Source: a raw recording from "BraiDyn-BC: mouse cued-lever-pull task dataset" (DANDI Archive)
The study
Water-restricted, head-fixed mice learned over 15 sessions to pull a lever with the right forelimb within 1 s of a tone and hold it for water, during wide-field calcium imaging of the dorsal cortex. The collection relates cortex-wide activity to movement and learning.

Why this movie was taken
It is one of many routine recordings, not chosen for its content: day 15 of 15, male VGluT1-Cre::Ai162 mouse VG1-GC#61, awake. GCaMP6s in excitatory neurons reports population calcium, not single cells, through intact skull. Olfactory bulbs top, visual cortex bottom, left hemisphere left. Left panel: blue-excited fluorescence, fixed contrast. Right panel: blue minus violet dF/F against each pixel's 25th percentile in the clip, -5.2% (black) to +24.1% (white); some blood-flow signal may remain on vessels. Excerpt 0-59.4 s, 199 frames, 0.3 s each (9 raw frames averaged), so faster changes are blurred. No scale. Tones (0.2 s): 3.9 s (successful pull, water 4.2 s) and 29.1 s (pull too short, no water). Many pulls occur without a tone; longer bouts include 4.0-5.8, 39.4-41.8 and 51.9-55.8 s. Lick contacts: 4.4-5.1, 52.4-52.9 s. Load-sensor body movement was also recorded.

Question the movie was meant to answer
Does activity across the dorsal cortex change around tones, lever pulls, licking and body movement, and if so where and when?

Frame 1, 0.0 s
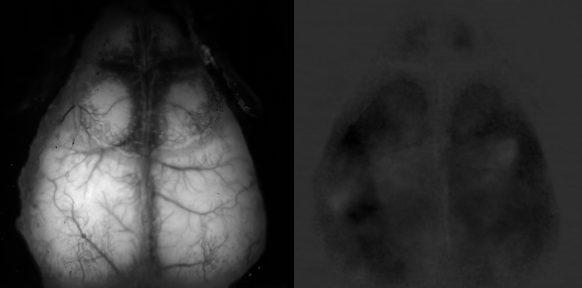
The excitatory neurons of the dorsal cortex are mostly quiet as the clip opens. GCaMP6s in these VGluT1-lineage cells brightens when spiking and synaptic input raise intracellular calcium, so each point sums many neurons and their superficial dendrites and axons, seen through the skull. The raw view lays out both hemispheres, from the frontal motor areas behind the olfactory bulbs, through somatosensory cortex, to visual cortex at the back, with surface vessels and the midline sinus absorbing light.

In other mouse studies, forelimb movement engages the opposite motor and somatosensory cortex, licking engages anterolateral and orofacial areas, and arousal or body movement raises activity broadly. Here a trained, thirsty mouse pulls with its right forelimb, so the left forelimb areas should be most directly involved; the experiment asks how tone, pull, licking and body movement each recruit the cortex.

Now, almost 4 s before the first tone, most of the cortex sits at or just below its 25th-percentile reference. It is not uniform: left lateral cortex holds the lowest patches, while a small lateral patch on the right, probably somatosensory, is slightly raised. This probably reflects ongoing spontaneous activity, although incompletely corrected blood flow could contribute to such small differences.

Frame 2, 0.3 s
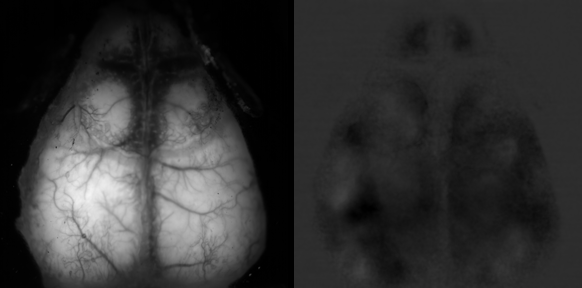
The cortex stays in its low, spontaneous state, with small local shifts rather than a coordinated response. The left frontal and anterolateral cortex, low at the start, recovers toward its reference. A strip of left lateral cortex, probably somatosensory, rises slightly, next to a more posterior patch that remains the lowest in the hemisphere. The small raised patch on the right fades, while posterolateral cortex lifts faintly on both sides, perhaps in visual areas. Both olfactory bulbs dip together.

Patches rising and falling separately within 0.3 s fit ongoing cortical activity, in which local excitatory populations drift in and out of weak synchrony; GCaMP6s decays slowly, so a fading patch probably reflects calcium clearing after earlier firing. The matched dip in the bulbs could instead be residual blood-flow signal or slight brain movement. No tone has sounded yet, and these changes are too small and scattered to assign to a movement.

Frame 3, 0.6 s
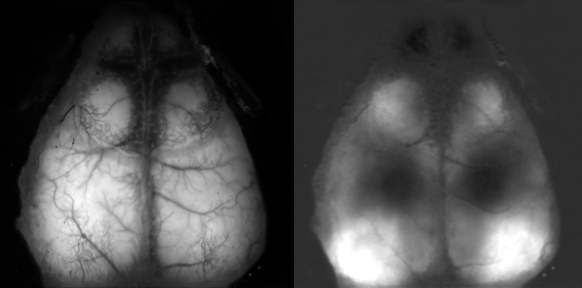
The excitatory cortex leaves its quiet state in a large, coordinated activation of both hemispheres. Within one 0.3 s sample, posterolateral visual areas brighten to the top of the dF/F range and the frontal motor areas rise by about 12%, a little more on the left. Medial posterior cortex rises less, while a central patch on each side, probably limb somatosensory, stays near its reference. The faint posterolateral lift at 0.3 s may have been the start of this event.

Such matched timing suggests shared drive, perhaps from thalamus, neuromodulators or callosal and long-range cortical connections. Blood flow alone is unlikely to produce so fast and large a rise, and the olfactory bulbs dip slightly instead of brightening, which argues against a general illumination change.

No tone has sounded and no lever pull is recorded. Body movement over these first 2 s averages only 0.7 of the session mean, so a vigorous movement is unlikely. A small movement, an arousal shift, visual input or a spontaneous event could be responsible; the spared central cortex and near symmetry do not suggest a response confined to right-forelimb control.

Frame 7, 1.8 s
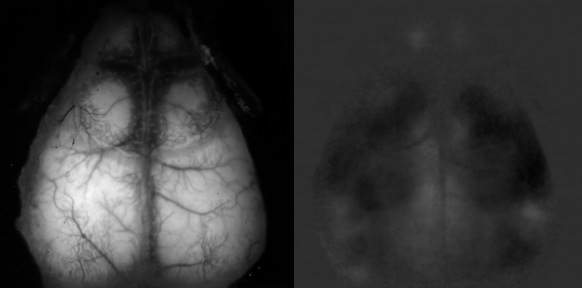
The cortex-wide activation proves brief: excitatory firing has probably largely stopped, and calcium is clearing from the back forward. Visual areas fall first, from over 20% to about 10% by 0.9 s and 3% by 1.2 s, while frontal motor cortex still holds about 10% at 0.9 s and fades by 1.5 s. So steep a visual fall leaves little room for continued strong firing, given GCaMP6s's slow decay.

The central, probably limb somatosensory, patches deepen below reference at 0.9 s while neighbouring areas are still raised, then recover by 1.5 s, which could mean suppression there during the event. By 1.8 s frontal and lateral cortex on both sides drops below reference, most strongly on the right, leaving a faintly raised medial posterior strip and a small right lateral patch. Reduced firing after the burst could explain this, but so could delayed, incompletely corrected blood flow.

The olfactory bulbs stay slightly low until 1.2 s, then rise a little, out of step with the cortex. No tone or lever pull occurs, so the trigger remains unknown.

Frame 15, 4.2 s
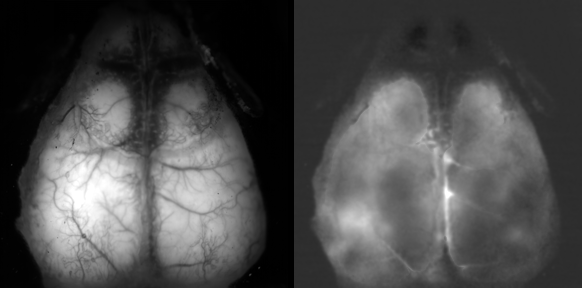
The excitatory cortex goes from local events in a still animal into a cortex-wide activation that starts before the tone and pull. Body movement averages only 0.3 of the session mean over 2-4 s. After the low state deepens to 2.4 s, small posterolateral, probably visual, areas brighten on both sides at 2.7 s, with a medial frontal rise that is clearer on the left. Both weaken by 3.3 s while the central, probably limb somatosensory, patches stay about 5% below reference.

At 3.6 s, in the sample just before the tone, frontal cortex jumps to about 10% on both sides, with left posterolateral cortex. Tone and pull cannot have caused this start; preparation for a pull, expectation or arousal could. At 3.9 s, with the tone, frontal cortex reaches 17% on the left and 13% on the right, and left posterolateral cortex 16% against about zero on the right. That left bias suits a right-forelimb pull, but it was building beforehand.

At 4.2 s, with pulling under way and water arriving, frontal cortex softens and the central patches rise on both sides. The midline sinus now glows, its raw fluorescence up by about 40%. Blood leaving the sinus, or brain motion, is likely: movement onset raises even calcium-insensitive fluorescence by vessel constriction in other mouse work (PMC12119086). Some of the broad rise may therefore not be neuronal.

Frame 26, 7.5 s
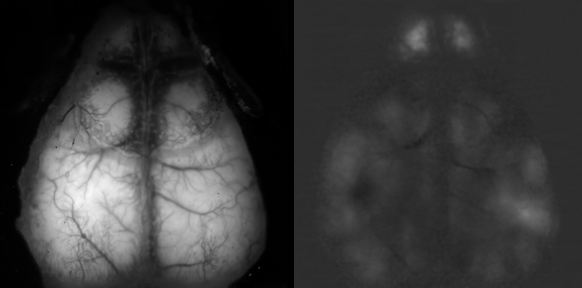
The excitatory activity moves from frontal cortex into the central, probably limb somatosensory, areas that the earlier events spared. During licking, at 4.8 s, anterolateral frontal cortex is still high though past its peak, and a central patch rises on each side, about where limb areas should lie. By 5.4 s, with licking over but pulling continuing, these patches lead at about 15%. Touch and limb feedback probably drive them, though the equally strong right hemisphere means right-forelimb input alone cannot explain it.

After pulling ends at 5.8 s, frontal cortex fades first, while an oblique band toward lateral, possibly whisker, cortex persists on both sides until 6.9 s, then largely collapses by 7.5 s, leaving a right lateral patch. Body movement stays above average, 2.2 times the session mean over 4-6 s and 1.5 times over 6-8 s, so feedback from movement beyond the lever probably sustains firing after the pull. The midline vessel signal is gone by 5.7 s, so the later band is more likely neuronal.

The olfactory bulbs switch from low to high by 5.4 s and keep climbing to about 7 s, well after the central peak, possibly from sniffing or blood flow.

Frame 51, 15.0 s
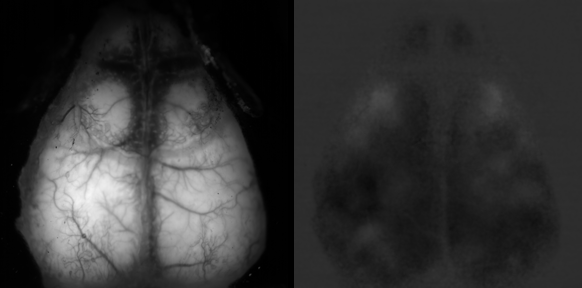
The excitatory cortex sinks while the mouse is still, then activates again with each uncued pull. Body movement falls to 0.2 of the session mean over 8-10 s, and central, probably limb somatosensory, areas sit 4-5% below reference on both sides from 8.4 to 9.0 s. The olfactory bulbs stay high longer, returning to reference by 9.3 s, so they follow their own course, perhaps breathing or local blood flow. Anterolateral frontal cortex rises alone, to about 6%, from 9.0 to 9.6 s, and is fading at 9.9 s.

A pull at 10.2-10.5 s has no tone, yet somatosensory and frontal cortex on both sides rise together, peaking near 10.8 s with central areas at 7%, while visual cortex stays low. By 11.4 s this has gone, frontal cortex is below reference, and weak central patches remain. A brief pull at 11.9 s brings almost no rise.

A longer uncued pull, 13.1-13.7 s, again fills somatosensory cortex on both sides from 13.2 s, to about 6% at 13.5-13.8 s, stopping sharply before visual cortex. This nearly inverts the early visual-frontal events, so no single global arousal signal explains both; movement command and limb feedback fit this pattern better. By 15.0 s it has collapsed, leaving paired anterolateral frontal patches, possibly orofacial, and a small left posterolateral one.

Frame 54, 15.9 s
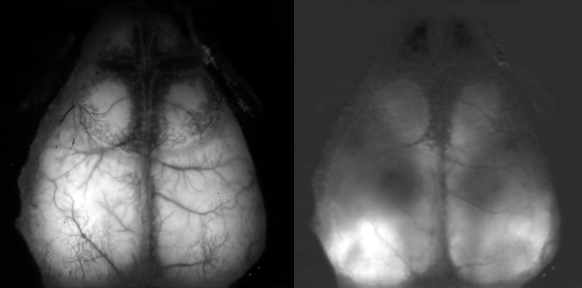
The excitatory cortex launches another visual-frontal activation, this time with a staggered onset and just ahead of an uncued pull. The small left posterolateral patch strengthens slightly at 15.3 s, then left visual areas rise to 11% at 15.6 s while the right reaches only 3%. The pull begins at 15.8 s, and by 15.9 s both sides are strongly active, 22% on the left and 15% on the right. Frontal activity spreads medially from the paired anterolateral patches, and medial posterior cortex joins in.

The central, probably limb somatosensory, patches are lowest at 15.3 s and only 2-4% above reference at 15.9 s, so their relative sparing recurs. The olfactory bulbs remain low, again arguing against an overall illumination change.

A left visual start followed by bilateral spread could reflect callosal and long-range recruitment, or shared thalamic or arousal drive arriving unevenly. The left start also suits preparation for a right-forelimb pull, though visual cortex is not an obvious source of it. Faint edges along the skull margin at 15.9 s hint at slight brain motion, but motion alone would not produce such broad, smooth brightening.

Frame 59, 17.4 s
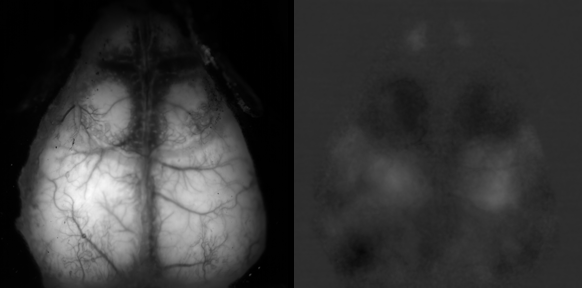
The excitatory cortex hands its activity from visual-frontal to central limb somatosensory areas, repeating the order seen around the first pull. Again there is a pull, at 15.8-16.3 s, but no tone or water, so neither is needed for the sequence. Visual areas halve by 16.2 s. The previously spared central areas then rise on both sides, leading by 16.5 s and stronger on the right, 11% against 9% on the left, at 16.8 s. This comes 0.7-1 s after pull onset, so limb and body feedback are likely drivers, and the right-sided strength does not favour right-forelimb input alone. Weak midline vessel edges at 16.5 s fit brief motion or blood flow, but the central patches outlast them.

Frontal cortex dims from 17.1 s and falls below reference by 17.4 s, leaving paired central patches. A small left visual spot also drops below reference; local suppression or residual blood flow could explain it. The olfactory bulbs again switch from low to high, peaking around 16.8-17.1 s, so sniffing or a vascular response may accompany these sequences.

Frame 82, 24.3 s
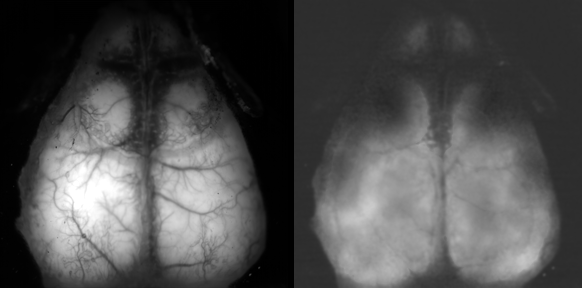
The excitatory frontal cortex fires in repeated bilateral flashes, one of which recruits visual cortex, before a pull brings one of the broadest activations so far. Anterolateral frontal areas flash to about 13% at 19.5 s, fade by 19.8 s, and return at 20.1 s together with strong visual activity on both sides while central limb somatosensory areas stay spared. A brief uncued pull follows at 20.7 s, when frontal and visual activity has faded and central areas lead at 8%. All of this is falling by 21.0 s.

Frontal flashes recur at 21.3 and 22.5 s, each over 10%, with the rest of cortex low; visual areas sink deeply by 21.9 s. They may be orofacial, but no lick contacts occur, so licking is not needed to engage them. The olfactory bulbs are raised at 21.0 s, after the central rise, and near reference during the flashes.

Frontal cortex falls by 23.4 s as a medial posterior strip, probably retrosplenial, begins to rise. An uncued pull starts at 23.6 s, and by 24.3 s nearly all posterior cortex is strongly active, extending forward along medial frontal cortex but sparing anterolateral areas. Central cortex now joins visual cortex, so its earlier sparing is not fixed. Body movement averages 1.7 times the session mean over 22-24 s, so movement plausibly drives much of this. Vessels stay darker than surrounding tissue, which favours a neuronal source.

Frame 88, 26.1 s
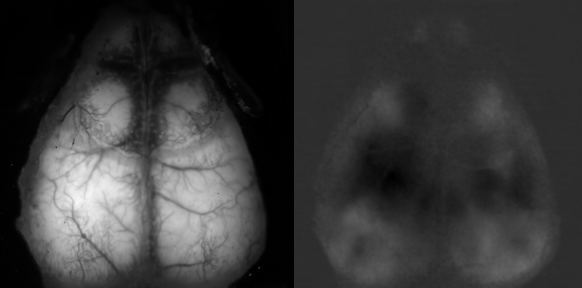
The excitatory cortex reverses its usual order here, passing activity from central somatosensory areas to a visual-frontal event. The broad posterior activation holds until 24.9 s, strongest in a left lateral patch, possibly whisker cortex, while anterolateral frontal areas stay below reference. The uncued pull ends at 24.5 s, and central cortex then drops from about 14% at 24.6 s to 3% at 25.2 s, as loss of limb feedback would predict, while the anterolateral patches rise on both sides. Posterolateral visual areas, still raised, flare to the top of the range at 25.5 s as central cortex sinks further. A fixed visual-to-somatosensory sequence therefore does not hold; competing networks, or separate inputs that end and begin at different times, could produce the switch.

The visual flare halves by 25.8 s and is nearly gone at 26.1 s, when central areas lie below reference, especially on the left. Such rapid drops are steep for GCaMP6s clearance, so blood-flow correction or slight motion may exaggerate them.

The olfactory bulbs dip at 25.5 s but rebound at 25.8 s while central cortex stays low, so they do not simply follow central activity. No tone or pull accompanies the visual flare.

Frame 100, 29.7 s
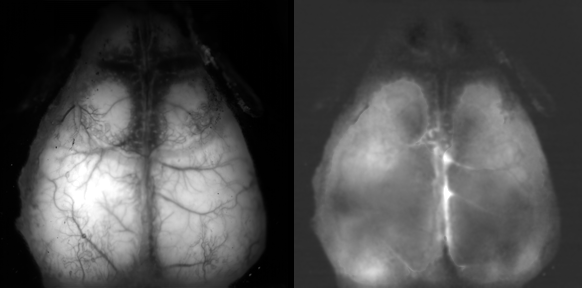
The excitatory cortex runs through a visual-frontal event in a still mouse, then gives a broad response around the second tone and pull. Body movement is only 0.1 of the session mean over 26-28 s. From paired anterolateral frontal patches at 26.7 s, activity spreads through frontal and visual cortex by 27.3 s and peaks in visual areas, at about 15%, at 27.6 s, so vigorous movement is not needed for such an event. Central limb somatosensory areas lie far below reference before and after it. By 28.8 s visual activity has gone and only frontal patches persist.

Left visual cortex rises again to 8% in the 29.1 s sample, which contains the tone and precedes the pull at 29.3 s. The sound, preparation or another spontaneous event could cause this, and one trial cannot tell.

By 29.7 s the central lows are gone and activity is broad on both sides, strongest in a left patch just behind frontal cortex, probably forelimb sensorimotor. This left bias fits right-forelimb command and feedback better than the pattern after the first pull, though general movement probably adds the bilateral part. The midline sinus glows as in the first trial, with raw fluorescence up by over 40%, so reduced blood in the sinus or brain motion inflates some of the rise. This pull earned no water, so reward is not needed for either the glow or the broad rise.

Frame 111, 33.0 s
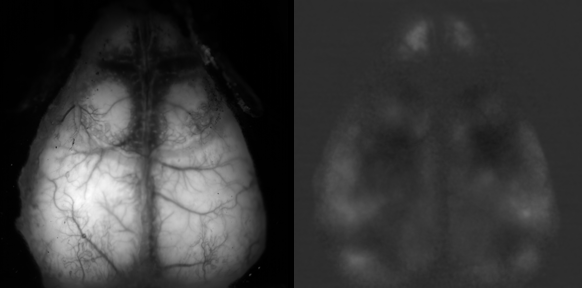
The excitatory cortex passes activity from frontal to somatosensory areas, much as it did after the first pull but now without water or lick contacts, so neither is needed for this sequence. At 30.3 s the midline glow is gone while broad activation remains, strongest in left sensorimotor and left posterolateral cortex, which supports a neuronal source for this part. Frontal cortex fades by 30.9 s and its anterolateral part reaches or drops below reference by 32.1 s, leaving paired medial frontal patches.

Somatosensory cortex stays raised until 31.8 s, its oblique posterior edge reaching lateral, perhaps whisker, areas on both sides. Body movement is high, 1.8 times the session mean over 30-32 s, so feedback from movement beyond the short pull probably sustains it. A second, uncued pull runs from 31.6 to 32.4 s, yet central cortex falls through it, from about 8% to 3%, without a new rise. Pulling alone is therefore not enough to keep limb areas active. By 33.0 s central areas are near reference, with weak lateral and posterolateral activity persisting.

The olfactory bulbs again switch from low to high, peaking near 32.1 s and outlasting the central activity; sniffing or blood flow remains possible.

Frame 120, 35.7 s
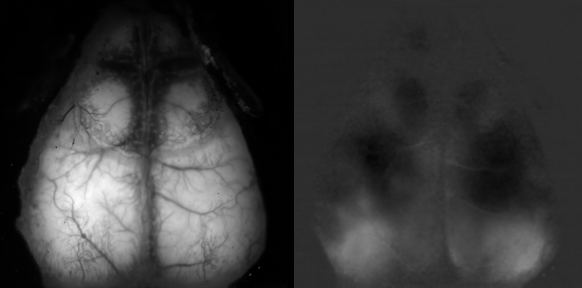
The excitatory cortex passes from a deep low through a brief, unusually even activation into a visual event that leaves frontal cortex behind. By 33.6 s frontal and somatosensory areas lie below reference, more deeply on the left, while small posterolateral, probably visual, patches persist on both sides until about 33.9 s. The lows are recovering by 34.2 s.

At 34.8 s, just after a brief uncued pull at 34.5 s, both hemispheres are raised by about 4-5% with little regional contrast. Movement or the arousal that goes with it is the likely driver. The darker vessels and midline favour tissue calcium, but the olfactory bulbs rise too, so a shared optical or blood-flow component cannot be excluded.

By 35.4 s this has collapsed, leaving paired anterolateral frontal and lateral patches. In the 35.7 s sample, visual cortex rises to about 8% on both sides as central and medial frontal areas drop below reference. A longer uncued pull begins within that sample, at 35.8 s, so movement onset or its preparation could contribute, although earlier pulls did not all bring a visual rise. Weak frontal patches again precede it but fade as it begins, so "visual-frontal" activity is not one fixed unit. Faint bright vessels suggest slight motion or residual blood flow.

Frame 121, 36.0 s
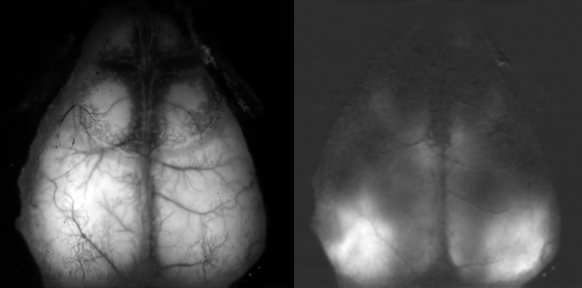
The excitatory cortex strengthens its mainly visual activation as an uncued pull gets under way, and other areas join only weakly. Posterolateral visual areas climb to about 20% on both sides, slightly more on the left. Medial cortex also rises along the midline, from probable retrosplenial areas forward to medial motor cortex. The frontal lows have lifted, but anterolateral frontal cortex reaches only about 2%, so it lags far behind; staggered recruitment by a shared drive is possible.

Central limb somatosensory areas climb from deep lows to 2-4% above reference, with the right still below its surroundings. They are much less active than visual cortex but no longer falling, perhaps as suppression lifts and limb feedback from the pull begins to arrive. Vessels have switched from faintly bright to dark against the tissue, favouring calcium as the main source, although slight motion may contribute to their edges. No tone explains the rise; the pull that began at 35.8 s, or the state leading up to it, is the nearest candidate.

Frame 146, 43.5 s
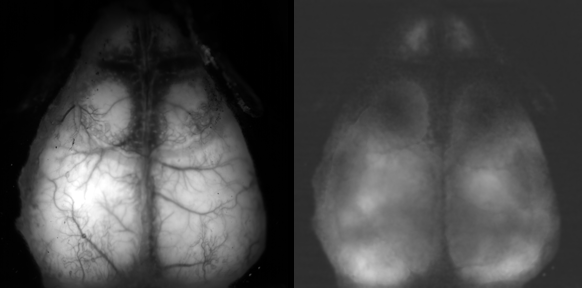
The excitatory cortex hands activity from visual to central somatosensory areas once more, and keeps them active through a run of uncued pulls. A pull lasts from 35.8 to 36.9 s, and by 37.2 s visual cortex is near reference while oblique central-to-lateral bands, probably limb and whisker areas, are raised on both sides. Limb feedback from the pull and body movement, 2.2 times the session mean over 36-38 s, probably drives them. They fade by 39.0 s.

A long bout starts at 39.4 s. Central cortex recovers from 2-3% at 39.3 s to 6% at 39.6 s, as the midline sinus glows weakly, probably through blood flow or brain motion tied to movement. It reaches about 12% by 41.4 s, while anterolateral frontal areas stay at or below reference, so pulling need not keep them elevated. The bilateral pattern suggests bodily feedback beyond the right forelimb.

After pulling stops at 41.8 s, central patches persist with continued body movement. A focal left posterior visual spot at 42.3 s gives way to bilateral visual activity by 42.6 s, peaking at 42.9 s just before a short pull at 43.0 s, perhaps from visual input, preparation or spontaneous recruitment. The bulbs dip at 39.6 s and otherwise stay high, broadly in step with central activity.

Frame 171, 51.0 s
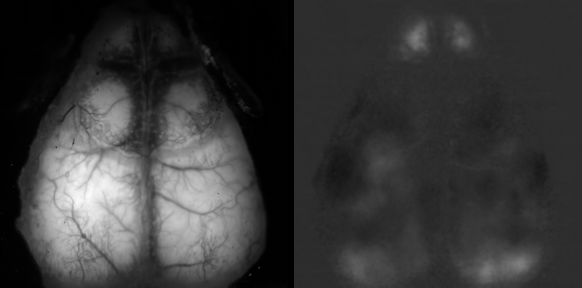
The excitatory cortex alternates between somatosensory activity after short pulls and quieter or visual-dominated states, with no tone or lick contact. The combined central-visual activity, refreshed by a pull at 43.0-43.3 s to a central peak near 43.8 s, fades to a diffuse rise by 44.7 s. After another uncued pull at 45.1-45.6 s, central-to-lateral bands, probably limb and whisker areas, reach 11% on both sides by 45.9 s and end sharply before visual cortex. They collapse by 47.4 s, then return more weakly, to 6%, after a brief pull at 48.0 s. Limb feedback fits both rises, and even the shorter pull engages both hemispheres.

The midline glow appears at 45.9 s and again at 48.0 s, within about half a second of these pulls, so it does accompany pulling even without tone or water. The bands' breadth still favours calcium.

Visual cortex activates from 48.9 s and peaks at 49.5 s on both sides, more on the left, before the next short pull at 50.0 s, while medial central areas fall. By 51.0 s the left has faded slightly more than the right, and lateral cortex lies below reference. The olfactory bulbs, near reference at 47.4 s, peak at 50.4 s despite weak central activity, loosening their link to it.

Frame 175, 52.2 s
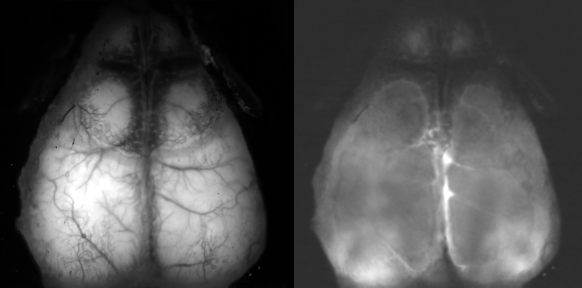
The excitatory cortex begins activating just before the long pull bout, then broadens as pulling starts. Visual activity, surviving mainly on the right at 51.3 s, strengthens by 51.6 s, while a left anterolateral-to-lateral patch, possibly forelimb or orofacial sensorimotor cortex, rises with a weaker right counterpart. Body movement over 50-52 s averages only half the session mean, so preparation for the pull or an arousal shift fits this left-biased start better than an earlier vigorous movement.

In the 51.9 s sample, as the bout begins, visual areas become strongly active on both sides, at 13-15%, and frontal cortex rises modestly, while central, probably limb somatosensory, patches reach only 3-5%. By 52.2 s those patches fill in to about 10% and visual activity holds at 14%, so the two now overlap instead of one replacing the other. The midline sinus and veins glow intensely, so blood flow or motion probably inflates the diffuse rise. This glow was already present weakly at 51.9 s, before the 52.4 s lick contacts, so tongue contact did not start it. The olfactory bulbs fall until 51.9 s, then rise slightly.

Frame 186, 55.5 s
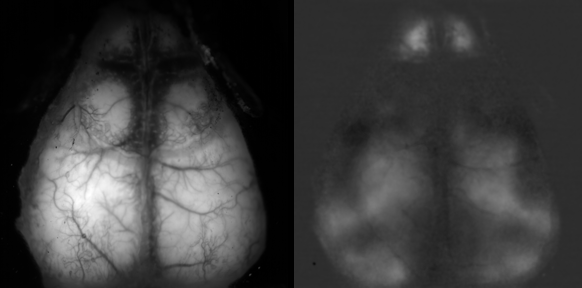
The excitatory cortex passes activity from visual to anterolateral to central somatosensory areas, completing the handover that began at 52.2 s. At 52.8 s, during licking, visual activity has faded to about 5% and anterolateral-to-lateral cortex is strongly active on both sides, as expected of orofacial sensorimotor areas; in other mice, tongue-jaw motor cortex lies anterolaterally and is needed for contralateral licking (PMC6859494). Frontal activity is still about 13% at 53.1 s and raised at 53.4 s, after the last lick contact at 52.9 s, through GCaMP6s decay or continued mouth or forelimb movement. Central cortex is also high throughout, at about 13%.

By 54.0 s anterolateral cortex has dropped sharply while the paired central patches, probably limb areas, climb to about 22% at 54.3 s, the strongest they reach, with bands toward lateral, perhaps whisker, cortex and a small left visual spot. Body movement is also at its highest, 2.3-2.4 times the session mean, so near-symmetric feedback from whole-body movement is more likely than right-forelimb input alone. By 55.5 s they have fallen to about a third of that peak although the bout continues, so pulling alone does not sustain it.

The midline glow weakens greatly by 53.4 s, before this peak, and vessels are dark by 54.9 s, favouring calcium as its source. The olfactory bulbs climb late, staying high as central cortex fades, perhaps with sniffing or blood flow.

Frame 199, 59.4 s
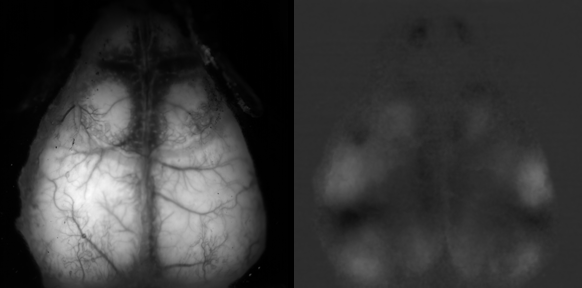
The excitatory cortex carries its central somatosensory activity past the end of pulling, then switches to a lateral pattern as the mouse grows still. Central patches hold near 6% from 55.5 s through 56.7 s, after the bout ends at 55.8 s, with bands reaching lateral, perhaps whisker, cortex. Such a plateau suggests ongoing bodily feedback more than GCaMP6s decay alone. By 57.6 s they have largely collapsed, and the olfactory bulbs fall with them, possibly as sniffing or blood flow changes. Body movement drops from 2.3 times the session mean over 54-56 s to 0.9, then to 0.1 over the last 2 s, in line with the central decline.

A left posterior visual focus outlasts them, then weakens by 58.8 s as paired lateral patches emerge, strengthening by 59.4 s with faint frontal partners. These are probably orofacial somatosensory areas, engaged without lick contact and almost without body movement. Just behind them, the former lateral ends of the bands sink below reference, so neighbouring territories exchange activity, perhaps through inhibition or changed sensory drive.

Across the clip, central limb cortex rises after most pulls and follows body movement closely, with or without a tone, whereas visual and frontal events follow it only loosely. Movement therefore probably explains much of the central signal, and internal state or other inputs more of the rest.

